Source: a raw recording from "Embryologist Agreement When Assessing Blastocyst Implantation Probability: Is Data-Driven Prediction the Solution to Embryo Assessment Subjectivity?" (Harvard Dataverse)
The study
The deposit holds 143 transmitted-light recordings, each of one human IVF embryo in a microwell. Its spreadsheets show that embryologists and a model graded the videos for implantation probability. There are no treatment or control groups.

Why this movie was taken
It is one of the 143 recordings collected for that grading, not chosen for any particular event, so it may be uneventful. One living embryo lies in a round culture microwell of a time-lapse incubator (EmbryoScope-type, inferred); the large ring is the wall of the well. Grey is label-free transmitted light at one focal plane, so structures out of that plane may be blurred or missed. No treatment is recorded; insemination method and culture conditions are unknown. 476 frames, about 15.0 min apart (slightly uneven), run from 0.8 h to 119.6 h on the instrument's clock; frame 100 = 25.5 h, 200 = 50.6 h, 300 = 75.6 h, 400 = 100.6 h. Clock zero is not stated (inferred: insemination). Pixel size is not recorded. Frames come from a compressed MP4, shrunk to 360 px, with well and time labels blanked, fixed contrast and no registration. Abrupt whole-field changes of position, focus or brightness are probably from the instrument or dish handling.

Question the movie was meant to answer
How does this embryo's appearance change over the recording, and when, as a basis for grading its implantation probability?

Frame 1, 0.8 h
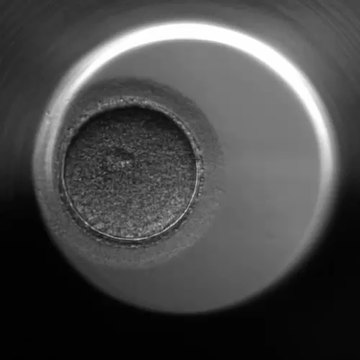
The system is a human egg at the very start of development: one large cell enclosed by the zona pellucida, the glycoprotein coat that holds the early embryo together until hatching. In human embryos generally, the fertilising sperm triggers calcium oscillations that restart meiosis. The egg extrudes a second polar body, two pronuclei form and fade, and cleavage begins at about a day. Maternal RNA and protein drive the first divisions, the embryonic genome takes over mainly around the 4- to 8-cell stage, and compaction and a fluid-filled blastocyst follow by days 4 to 5. The recording tests whether, and how punctually, this embryo passes these steps, the basis for grading its implantation potential.

At 0.8 h the embryo is still a single, uncleaved cell. Its round, evenly granular cytoplasm nearly fills the zona, seen as the broad pale coat around it, leaving only a thin, granular perivitelline space. No pronuclei are visible, as expected if clock zero is insemination. A small patch of coarser granules near the centre could be clustered organelles or a surface feature; it cannot be called a nucleus. No polar body is clear in this focal plane, and no cumulus cells remain, so the egg was probably denuded, as for ICSI. Fertilisation itself is not yet demonstrated.

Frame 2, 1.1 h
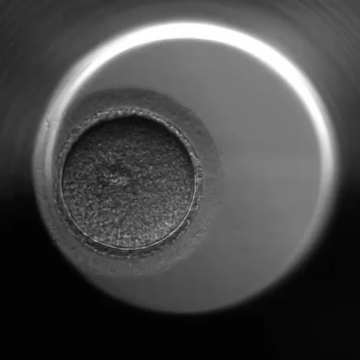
The egg passes no visible developmental step in this quarter hour or so. It remains one rounded cell of unchanged size, with no cleavage furrow, pronuclei or clear polar body. The cell and its zona have moved together while the well wall stayed put, so the whole egg has drifted or rolled in the well; this is not a contraction or cytoplasmic movement.

The central patch of coarse granules persists and travels with the egg, which makes it a real feature rather than noise. It also sits slightly differently relative to the cell's outline, most simply because the egg turned a little, though local organelle movement is possible.

If a sperm has activated this egg, calcium signalling and completion of meiosis II are probably under way, but neither can be seen here. In other human eggs the second polar body usually appears a few hours after insemination, so its absence now is not a delay.

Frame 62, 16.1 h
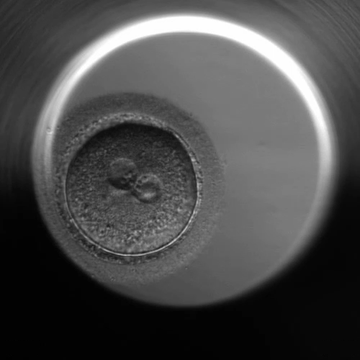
The egg has become a zygote: two pronuclei have formed and grown side by side near the cell centre. Only small coarse patches lie there at 3.6 and 6.1 h. Both pronuclei are outlined by 7.6 h, clear by 8.6 h, touching or overlapping in projection by about 9.6 h, and still intact at 16.1 h. This supports fertilisation, which the first note left open, although parental origin cannot be read here and no second polar body is clear in this plane.

In human zygotes generally, a new envelope forms around each chromatin set, nuclear import swells the pronuclei as DNA replicates, and dynein carries them together along microtubules from the sperm-derived centrosome. Here their centres stay roughly one pronuclear diameter apart from 7.6 to 16.1 h while both widen, so they probably meet mainly by growing; any longer approach was over, or out of view, before they could be outlined. Small round bodies inside both, probably nucleolar precursors, cluster toward the shared interface by 16.1 h; associated chromatin often gathers there before the first mitosis. No furrow has formed, and this timing is normal if clock zero is insemination.

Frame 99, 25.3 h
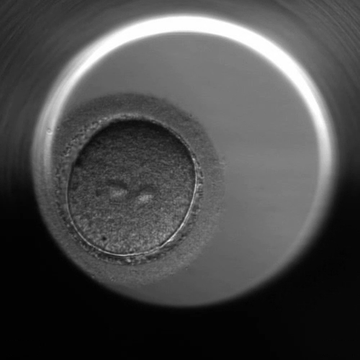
The zygote has probably left interphase and entered its first mitosis. Both pronuclei keep their rounded outlines through 22.3 h, are only partly outlined at 22.6 h, and are gone by 22.8 h. Two small smooth patches, already visible beneath the pronuclei by 21.1 h, remain at 25.3 h. As the pronuclei vanish, the coarse cytoplasmic granularity becomes finer and more even, fitting a cell-wide change rather than a local one, although a focus shift could contribute.

Just before this, from 20.8 to 22.1 h, the cell draws away from the lower side of the zona, carrying both pronuclei with it, and has largely settled back by 22.6 h. A passing cortical contraction would explain this, but the cell simply shifting inside the zona would look similar.

In human zygotes generally, CDK1-cyclin B disassembles the nuclear envelopes, and spindle microtubules then capture both parental chromosome sets. The two patches may be organelle-poor zones around the spindle or its poles, though they predate envelope breakdown; chromosomes cannot be resolved.

By 25.3 h the cell is slightly narrower and has pulled away from the zona on one side, perhaps from cortical tension before cytokinesis. No furrow is present. Pronuclear loss between 22.3 and 22.8 h is punctual if clock zero is insemination.

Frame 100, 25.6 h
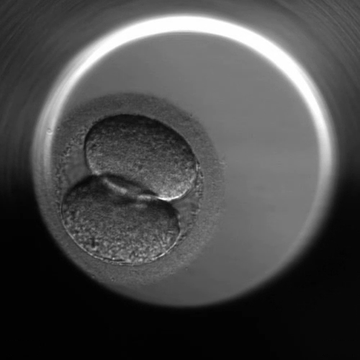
The zygote has cleaved into two blastomeres within one frame interval, confirming that it was in its first mitosis. A deep cleft now crosses the whole cell. Its ends open into new perivitelline space inside an unchanged zona, and the daughters look similar in size, with no obvious fragments.

In animal cells generally, the anaphase spindle activates RhoA at the equator, and an actomyosin ring pulls the membrane inward. Furrow ingression was too fast to catch here, and this plane cannot show whether a cytoplasmic bridge remains. Bright and dark streaks along the contact are probably folded or sloping new membrane. Coarse granules now fill the lower daughter's cytoplasm away from the cleft, perhaps organelles displaced by the spindle, or a focus difference. No daughter nuclei are visible.

The cleft runs nearly parallel to the line joining the earlier smooth patches. Unless the cell rotated, they were not opposite spindle poles, as I suggested; an equatorial zone around the chromosomes fits better. Two-cell timing is normal if clock zero is insemination.

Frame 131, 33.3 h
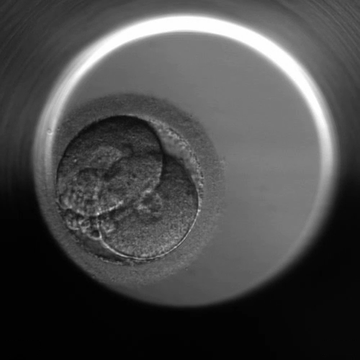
The embryo has most likely stayed at the two-cell stage, with its blastomeres rearranging and shedding small cytoplasmic fragments after cytokinesis. Small blebs appear at one end of the cleft by 26.1 h and become a cluster of rounded bodies by 30.8 h, which persists. They probably pinch off where the cortex is unstable, although a polar body could be among them.

The blastomeres shift most between 26.8 and 29.3 h, then nearly settle. Brief blastomere movement after the first cleavage is common in human embryos (PMC6521525). Their contact tilts until they overlap in projection: the curved line inside the upper cell continues the lower cell's outline, so it is probably that cell's edge seen through its neighbour. A third cell from an early division cannot be fully excluded.

A faintly outlined round profile in the upper cell at 27.3 to 27.6 h is probably a re-formed nucleus. Patches near the contact, in the lower cell from 28.3 h and more faintly in the upper, may mark nuclei too, but their envelopes are not clear. In human embryos this long interphase allows DNA replication before the next cleavage, so a pause to 33.3 h is not a delay.

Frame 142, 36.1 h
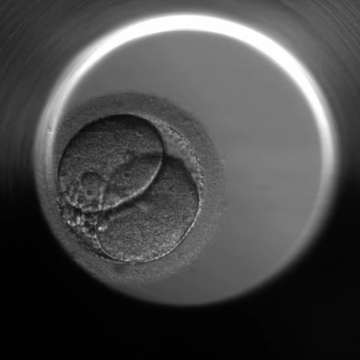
Both blastomeres are probably entering their second mitosis, though neither has cleaved. The coarse patches near their contact, my candidate nuclear regions, weaken from 34.3 h. The upper cell's is largely gone by 34.8 h, while a small remnant in the lower cell fades through 35.6 h. The cytoplasm meanwhile becomes finer and more even, as it did when the zygote lost its pronuclei. Nuclear envelope breakdown and microtubule reorganisation, which disperse organelles gathered around the nucleus, would explain this; a focus change is the main alternative, as no envelope or chromosomes were resolved.

The round body in the upper cell beside the fragments stays distinct throughout, so it is more likely an overlying fragment or polar body than a nucleus. The sharper lens-shaped overlap supports two overlapping cells rather than three.

Between 35.6 and 36.1 h the lower blastomere shifts and one flank flattens, dragging nearby fragments slightly. This may be cortical tension before cytokinesis, but no furrow is visible.

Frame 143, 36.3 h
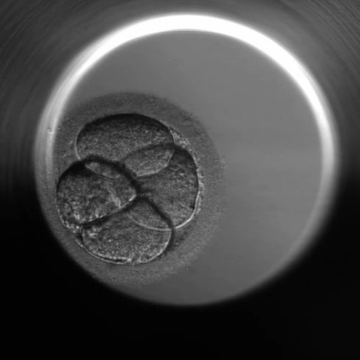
The embryo has gone from two cells to four within one frame interval: both blastomeres completed cleavage almost synchronously, about 10.7 h after the first division. This confirms the second mitosis suspected at 36.1 h and supports two rather than three cells before it. The upper blastomere probably produced the top and left cells, and the lower one the right and bottom cells, but no intermediate was caught. The four look broadly similar in size, and their lens-shaped overlaps show that they lie at different depths.

Near-simultaneous division suggests that the sisters' cell-cycle clocks, still run largely on maternal mRNA and protein, stayed closely matched. In other human embryos, such synchrony and a two-cell stage of this length are generally favourable signs.

The fragment cluster is no longer distinct. Coarse texture over the left cell may be fragments above or beneath it; resorption cannot be judged. No daughter nuclei are clear, as expected just after cytokinesis.

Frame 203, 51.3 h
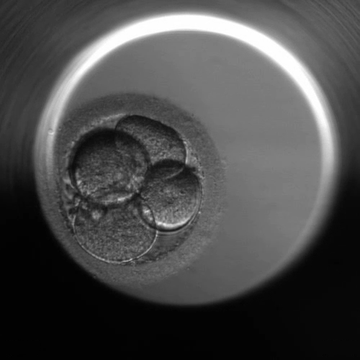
The embryo spends most of this interval in the long interphase of the four-cell stage, then starts its third round of cleavage, reaching about six cells by 51.3 h. By 38.8 h the left cell has moved over the top one, and the group packs more tightly before staying almost still to 46.3 h. Single rounded nuclei become discernible, most clearly in the right cell at 41.3 h and the bottom cell at 43.8 h. Elsewhere, human blastomeres replicate DNA and approach major embryonic genome activation around this stage; neither is visible here.

The right cell shifts against its neighbours by 48.8 h. The top cell divides first: at 50.1 h two overlapping profiles replace it, one at the upper right and one largely beneath the left cell. One frame later, at 50.3 h, nested outlines replace the right cell's single edge and persist, so its daughters most simply lie stacked at different depths. By 51.3 h the left and bottom cells are rounder, with finer cytoplasm and no clear nuclei, consistent with mitotic entry, so the four cell cycles have drifted apart by at least an hour. Fragments persist between the left and bottom cells, arguing against full resorption.

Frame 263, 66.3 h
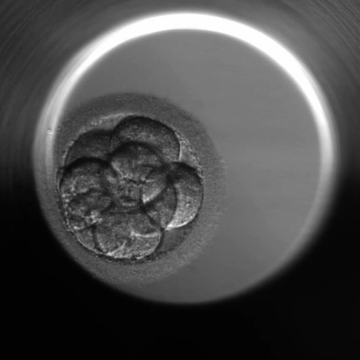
The embryo completes its third round of cleavage early in this interval, then spends the rest in a long eight-cell interphase. The bottom cell divides at 51.8 h and the left cell at 52.8 h, each within one frame interval, giving about eight smaller cells within an unchanged zona; overlap and fragments on the left leave the count slightly uncertain.

The four divisions span about 2.7 h, from 50.1 to 52.8 h, so the blastomeres' cycles are still fairly well matched but no longer as tightly as at the second round. In embryos that became top-grade blastocysts, the eight-cell stage came at 57.8 h on average (PMC7365527), so this timing is prompt if clock zero is insemination. From 56.3 h the outer cells barely move, while contacts among the central and lower-left cells slowly change and the central cell's lower border becomes harder to trace by 66.3 h. Strengthening E-cadherin adhesion or cells sliding in depth could explain this. The scalloped outline shows that the embryo has not compacted. In human embryos, major genome activation occurs around this stage, but it cannot be seen here.

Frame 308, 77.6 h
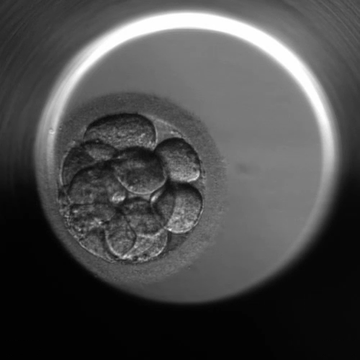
The embryo ends its long eight-cell interphase and begins its fourth round of cleavage. Until 75.8 h the outer cells hold their places, but the inner borders sharpen and a gap opens among the cells at the centre by 71.8 h. This weakens my earlier suggestion of strengthening E-cadherin adhesion; cells sliding in depth now seems likelier.

Between 77.3 and 77.6 h, within one frame interval, the tall right-hand cell is replaced by two rounded cells separated by a deep cleft, most simply its daughters. This is the first division seen for about 25 h. The central upper cell becomes rounder and larger in projection as it moves into the gap, perhaps through mitotic rounding or displacement by its dividing neighbour. A small lens-shaped profile between the top and upper-left cells is already present at 76.6 h, before any division is seen; it may be their overlap or a hidden cell coming into view, so about nine cells is the safest count.

Other cells, including the top one, look undivided, so this round is probably less synchronous than earlier ones. The embryo remains uncompacted and fragments persist on the left. In human embryos, a long eight-cell stage accompanies the shift toward embryonic gene control, so this pause alone does not indicate arrest.

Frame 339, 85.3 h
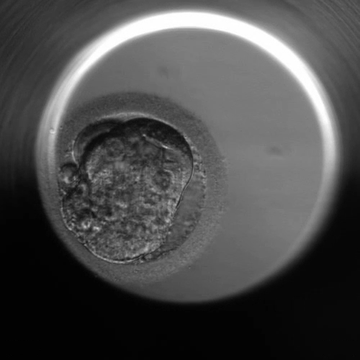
The embryo continues its fourth round of cleavage, then compacts into a morula, its blastomeres changing from separate, rounded cells into a cohesive mass. A bottom cell is replaced by two between 79.3 and 79.8 h, most simply its daughters, and more small rounded profiles crowd the upper left by 79.8 h and the centre by 80.6 h, some perhaps cells coming into view. Compaction overlaps these divisions: borders between the top and upper-right cells begin to fade by 80.1 h, while the right-hand cell is still round. That cell flattens against its neighbours by 81.3 h. The lower cells stay distinct until 82.8 h, and most borders are lost by 84.1 h. Meanwhile the mass shrinks away from the zona on the right, leaving granular material in the widened perivitelline space.

In human embryos, compaction depends on actomyosin contractility at the outer cortex, with E-cadherin holding contacts together; both probably act here. Lost borders mean tightly apposed membranes, not cell fusion, and cells can no longer be counted.

The fragments on the left remain largely excluded. At 85.3 h a thin-edged upper-left lobe may be an incompletely incorporated cell; no blastocoel is clear. This timing is normal if clock zero is insemination.

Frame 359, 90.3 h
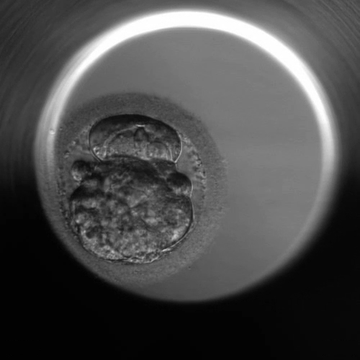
The morula keeps remodelling rather than settling into a smooth ball, and one side bulges out and flattens more than once while the rest stays compact. The upper-left lobe swells into a smooth dome at 86.3 to 86.8 h and has flattened back by 87.1 h. A small oval profile protrudes at the top by 87.8 h, a broader lobe lies flatter against the mass at 88.6 h, and a large smooth dome stands out from 89.6 h. These profiles cannot be traced as one cell.

The reversals fit competition between cortical contractility and cell adhesion, perhaps with cells rounding to divide; no division is resolved. In one series about 60% of human morulae loosened and recompacted at least once (PMC9883889). By 90.3 h a notch separates the dome from the mass; a clear zone lies under its thin outer wall, with small rounded profiles at its base. It may be one or more poorly integrated cells, or the thin wall of an early fluid space. In human embryos, ion transport draws water behind tight junctions to form the blastocoel, but overlapping cells could look similar, so blastulation is unproven.

The compact mass also draws away from the zona on the left, while fragments and a rounded body on its right shoulder remain outside it.

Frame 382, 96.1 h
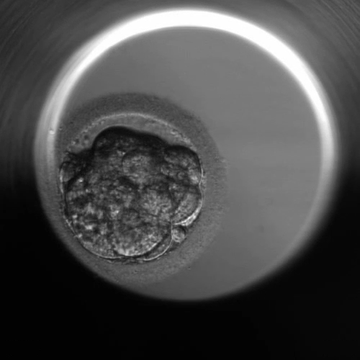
The embryo loses its protruding dome, draws the remaining lobe back toward the main mass and spreads to fill more of the zona, but it does not yet form a clear blastocoel. The dome's thin wall and clear space persist to 90.8 h, then shrink within two frames to a rounded profile beside a larger, finely granular one at 91.3 h. A small fluid blister emptying or poorly integrated cells turning would both fit. The larger profile shrinks from 91.6 h and is gone by 92.3 h, leaving a small refractile body stuck to the zona, at first tethered to the embryo by a thread. This favours withdrawal into the mass or lysis over simple turning out of the plane. The remaining lobe broadens and merges with the mass by 94.1 h, probably through adhesion and cortical tension.

Thin polygonal borders at 93.3 to 94.1 h suggest flattened, tightly joined outer cells, as expected of early trophectoderm, though lineage cannot be read here. By 95.1 h crescents separate along the right flank. By 96.1 h several rounded profiles stand out, perhaps from division, partial decompaction or small fluid pockets, and a small body lies apart at the lower right. Fragments on the left remain peripheral. In human embryos blastulation often begins around now, so its absence is not yet a delay.

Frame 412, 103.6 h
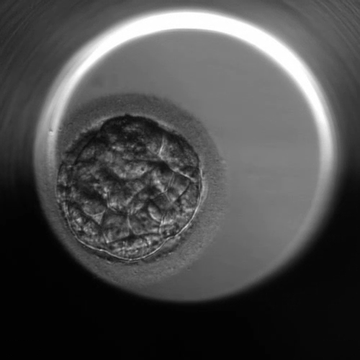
The embryo reseals into a smooth-surfaced, epithelium-like ball and is probably beginning blastulation. The profiles that stood out at 96.1 h flatten by 97.3 h. Lobes then reappear at the lower left and along the right flank by 98.6 h, before the outline becomes mostly continuous at 99.8 h. Such reversals suit cells rounding to divide or brief loosening of contacts, rather than lasting decompaction.

From 101.1 h thin polygonal borders sharpen across the embryo, and by 102.3 h a flattened, lens-shaped cell lines its lower edge. These features strengthen the case for early trophectoderm. By 103.6 h the embryo nearly fills the space beneath the zona, and the small body at its lower right is no longer distinct, perhaps pressed flat or hidden. Fragments on the left remain outside.

Fluid pumped behind tight junctions probably contributes to this spreading, although flattening alone could do so. No single cavity or inner cell mass is clear, and the zona has not visibly thinned, so any blastocoel is early. This timing is acceptable if clock zero is insemination.

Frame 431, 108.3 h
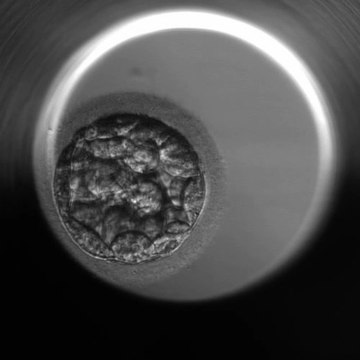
The embryo is progressing into blastulation: its outer cells behave as a sealed wall, and fluid is probably beginning to separate them from the cells inside. It enlarges modestly, and the gap at its lower right closes by about 105.8 h as the outer layer presses against the zona. Granular, lens-shaped cells line more of the rim, strengthening the case for trophectoderm.

Smooth spaces appear between cells, most clearly below the centre at 106.8 h. That one narrows by 107.6 h, and a gap lies right of the central cells by 108.3 h. In human embryos, Na+/K+-ATPase draws water through the trophectoderm into small pockets that later merge; shifting pockets fit this, although smooth, out-of-focus cells could look similar.

The bottom rim cell bulges inward and narrows by 108.3 h, perhaps rounding for mitosis, but no division is resolved. Coarse central cells may include future inner cell mass, though no dominant cavity sets them apart. A small body remains outside at the upper left. The zona is at most slightly thinner, so this is an early blastocyst at most.

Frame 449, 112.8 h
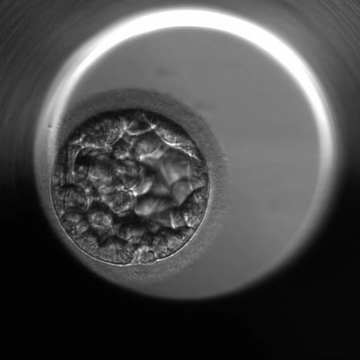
The embryo becomes an early blastocyst: one fluid-filled blastocoel opens and stays open, resolving the doubt left by the shifting pockets. The space right of the central cells at 108.3 h is a clear cavity by 109.1 h and widens by 109.8 h. It then persists with smaller changes in shape, and out-of-focus polygonal cells, probably its trophectoderm floor or roof, show through it.

Ion-driven water entry and pocket coalescence probably produce this quick opening; hydraulic pressure may also help separate cell contacts. Coarse, rounded cells become concentrated on the left and centre, candidate inner cell mass, though they are not yet a compact cluster and lineage is unmarked.

The broad bottom rim cell gives way to several smaller profiles by 109.8 h, consistent with division, though none is caught. A small body there, pressed against the zona, is probably an excluded fragment. The embryo enlarges only slightly and the zona barely thins, so expansion is still early.

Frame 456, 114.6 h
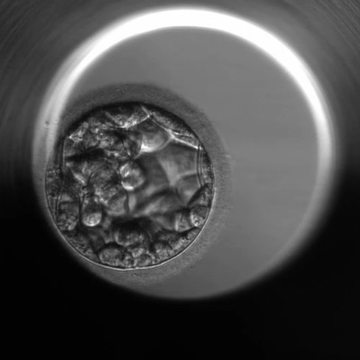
The blastocyst enters steadier expansion: fluid is probably now accumulating fast enough to stretch its outer wall. Its diameter grows by roughly 7% in under two hours, which would be about a fifth more volume if it stays spherical, and no collapse interrupts this. The zona appears slightly thinner on the right. Trophectoderm cells along both flanks flatten into narrow strips, and the upper-right wall draws into thin, taut borders from 113.8 h. Ion-driven water entry behind tight junctions would explain this pressure-led stretching, with the cells' cytoskeleton and junctions bearing the load.

The cavity reaches farther upward, and inner cells become better outlined by fluid. A rounded cell protrudes into it from the central group, while two lower-left cells round up by 113.3 h and remain distinct; loosened contacts are likelier than division, since no furrow is visible. The coarse left-central group remains the candidate inner cell mass, but it is still loose and irregular, with some cells perhaps excluded or trophectodermal.

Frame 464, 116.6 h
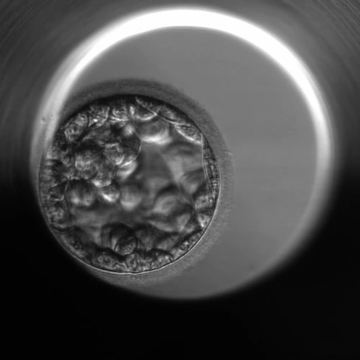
The blastocyst keeps expanding, and its inner cells start to gather on one side as fluid opens space around them. Its diameter grows by about another 7%, mostly after 115.3 h and without collapse, and the zona is now clearly thinner. Continued ion-driven water entry behind sealed trophectoderm junctions probably supplies the pressure that stretches both.

The cavity now reaches beneath the left-hand cells, which shift upward and draw together into a more rounded cluster at the upper left by 116.3 to 116.6 h. This strengthens it as the candidate inner cell mass. Adhesion and cortical tension may be compacting it while fluid clears its borders, though focal depth could contribute. The protruding cell becomes angular and is then partly hidden by the cluster, so it was probably not shed. Several rounded cells below remain poorly integrated.

Smaller cells line more of the left and upper rim, suggesting a more cellular trophectoderm, although no division is resolved. A distinct rounded body at the lower wall could be a rounded cell or fragment.

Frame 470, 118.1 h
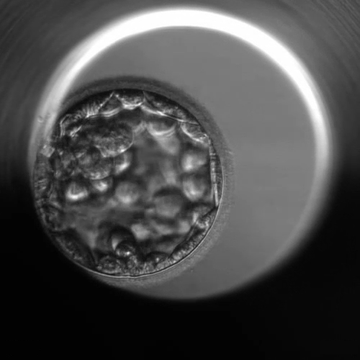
The blastocyst keeps expanding without collapse, and its candidate inner cell mass becomes more cohesive. Its diameter grows by another 5% or so while the zona thins further, so fluid is probably still entering faster than it leaks. The cells along the upper-left rim, rounded at 116.6 h, flatten into a thin band from 117.3 h, and the right wall draws into a taut strip. Both suit trophectoderm stretched by cavity pressure.

In the upper-left cluster, internal borders fade and the upper cells form a smooth oval lobe by 118.1 h. Adhesion and cortical tension probably draw them together, although lineage is unmarked and focal depth could blur the borders. Rounded cells just below are still incompletely integrated.

Along the right flank, a broad, flat profile narrows from 117.3 h, and two rounded cells bulge into the cavity by 117.8 h. Contraction or mitotic rounding could explain this; no furrow shows that they are sisters. The rounded body at the lower wall persists. The zona shows no clear breach, so hatching has not begun.

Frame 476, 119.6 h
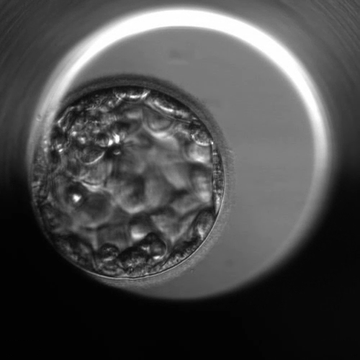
The blastocyst keeps expanding to the end of the recording, but its candidate inner cell mass loosens and remodels rather than settling into a compact ball. Its diameter grows by only about 3%, without collapse, so fluid is probably still entering a little faster than it leaks. The rounded cells on the right flank broaden and flatten without showing a furrow, and larger polygonal profiles spread across the cavity by 119.3 h, consistent with trophectoderm stretched under pressure.

The smooth lobe I took for growing cohesion was short-lived: it becomes a coarse mass at 118.3 h and an irregular cluster from 118.6 h, with small refractile bodies along its cavity edge that persist. These could be blebs, excluded fragments or debris from dying cells; apoptosis is common in human blastocysts but is unproven here. A rounded cell or vesicle below the cluster remains poorly integrated.

The embryo ends as an expanding, unhatched blastocyst, punctual if clock zero is insemination, with inner-cell quality less certain than its expansion.

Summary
The embryo builds a blastocyst inside its zona by dividing without growth, adhering, sealing an outer epithelium and filling with fluid. Two pronuclei, clear by 8.6 h, demonstrate a fertilised zygote; they lie side by side as they grow and are gone by 22.8 h. Cleavage gives two cells at 25.6 h, four at 36.3 h and about eight by 52.8 h. In other human embryos, maternal stores drive these early cycles and embryonic transcription then takes over. After a pause of about 25 h, a less synchronous fourth round begins at 77.6 h. The blastomeres compact between 80.1 and 85.3 h, while this round is still under way, probably through cortical actomyosin tension and E-cadherin adhesion. The morula bulges and regathers until about 99.8 h, when a continuous outer layer, probably trophectoderm, forms. Shifting spaces become a lasting blastocoel at 109.1 h. Ion-driven water entry probably powers its expansion: from 108.3 to 119.6 h diameter rises by roughly a quarter, about doubling volume if spherical, while the zona thins. The embryo ends unhatched.

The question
The movie answers how and when appearance changes clearly for most steps, but only partly supports grading. Key evidence is two pronuclei (7.6 to 22.3 h), cleavages at 25.6 and 36.3 h, a third round from 50.1 to 52.8 h, renewed division at 77.6 h, compaction by 84.1 to 85.3 h, a blastocoel at 109.1 h and expansion to 119.6 h. Regular early cleavage and expansion without collapse are favourable; if clock zero is insemination, timing lies within the spread reported for good-grade blastocysts (PMC7365527). Persistent fragments and a loose candidate inner cell mass at 118.6 to 119.6 h are less favourable. Loosening and recompaction of the morula is common in human embryos (PMC9883889), so its meaning here is uncertain. Exact cell numbers after about 80 h, lineage and chromosomes are uncertain, and no implantation outcome is shown.

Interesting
1. Fragments arise beside the first cleavage plane (26.1 to 30.8 h) and stay largely outside the compacted mass (85.3 to 103.6 h). They may lack the adhesion or contractility needed to join. Exclusion is fairly certain; their contents are not. Membrane, DNA and E-cadherin labelling in research-donated embryos could distinguish fragments, polar bodies and small cells.

2. Cleavage loosens step by step: two cells divide within one frame interval (36.3 h), four divide over about 2.7 h (50.1 to 52.8 h), then none is seen to divide for about 25 h before staggered division resumes (77.6 h onward). This could reflect the handover to embryonic gene control or a cell-cycle checkpoint. The pattern is fairly certain, the cause speculative. Nuclear and cell-cycle reporters with single-cell RNA sequencing would test it.

3. The candidate inner cell mass smooths by 118.1 h, then loosens as small refractile bodies appear at its cavity edge (118.3 to 119.6 h). Cell death, blebbing or lineage sorting could explain this; focus contributes doubt, so confidence is low to moderate. Focal stacks, live caspase or membrane dyes, and NANOG, GATA6 and CDX2 staining would separate these.

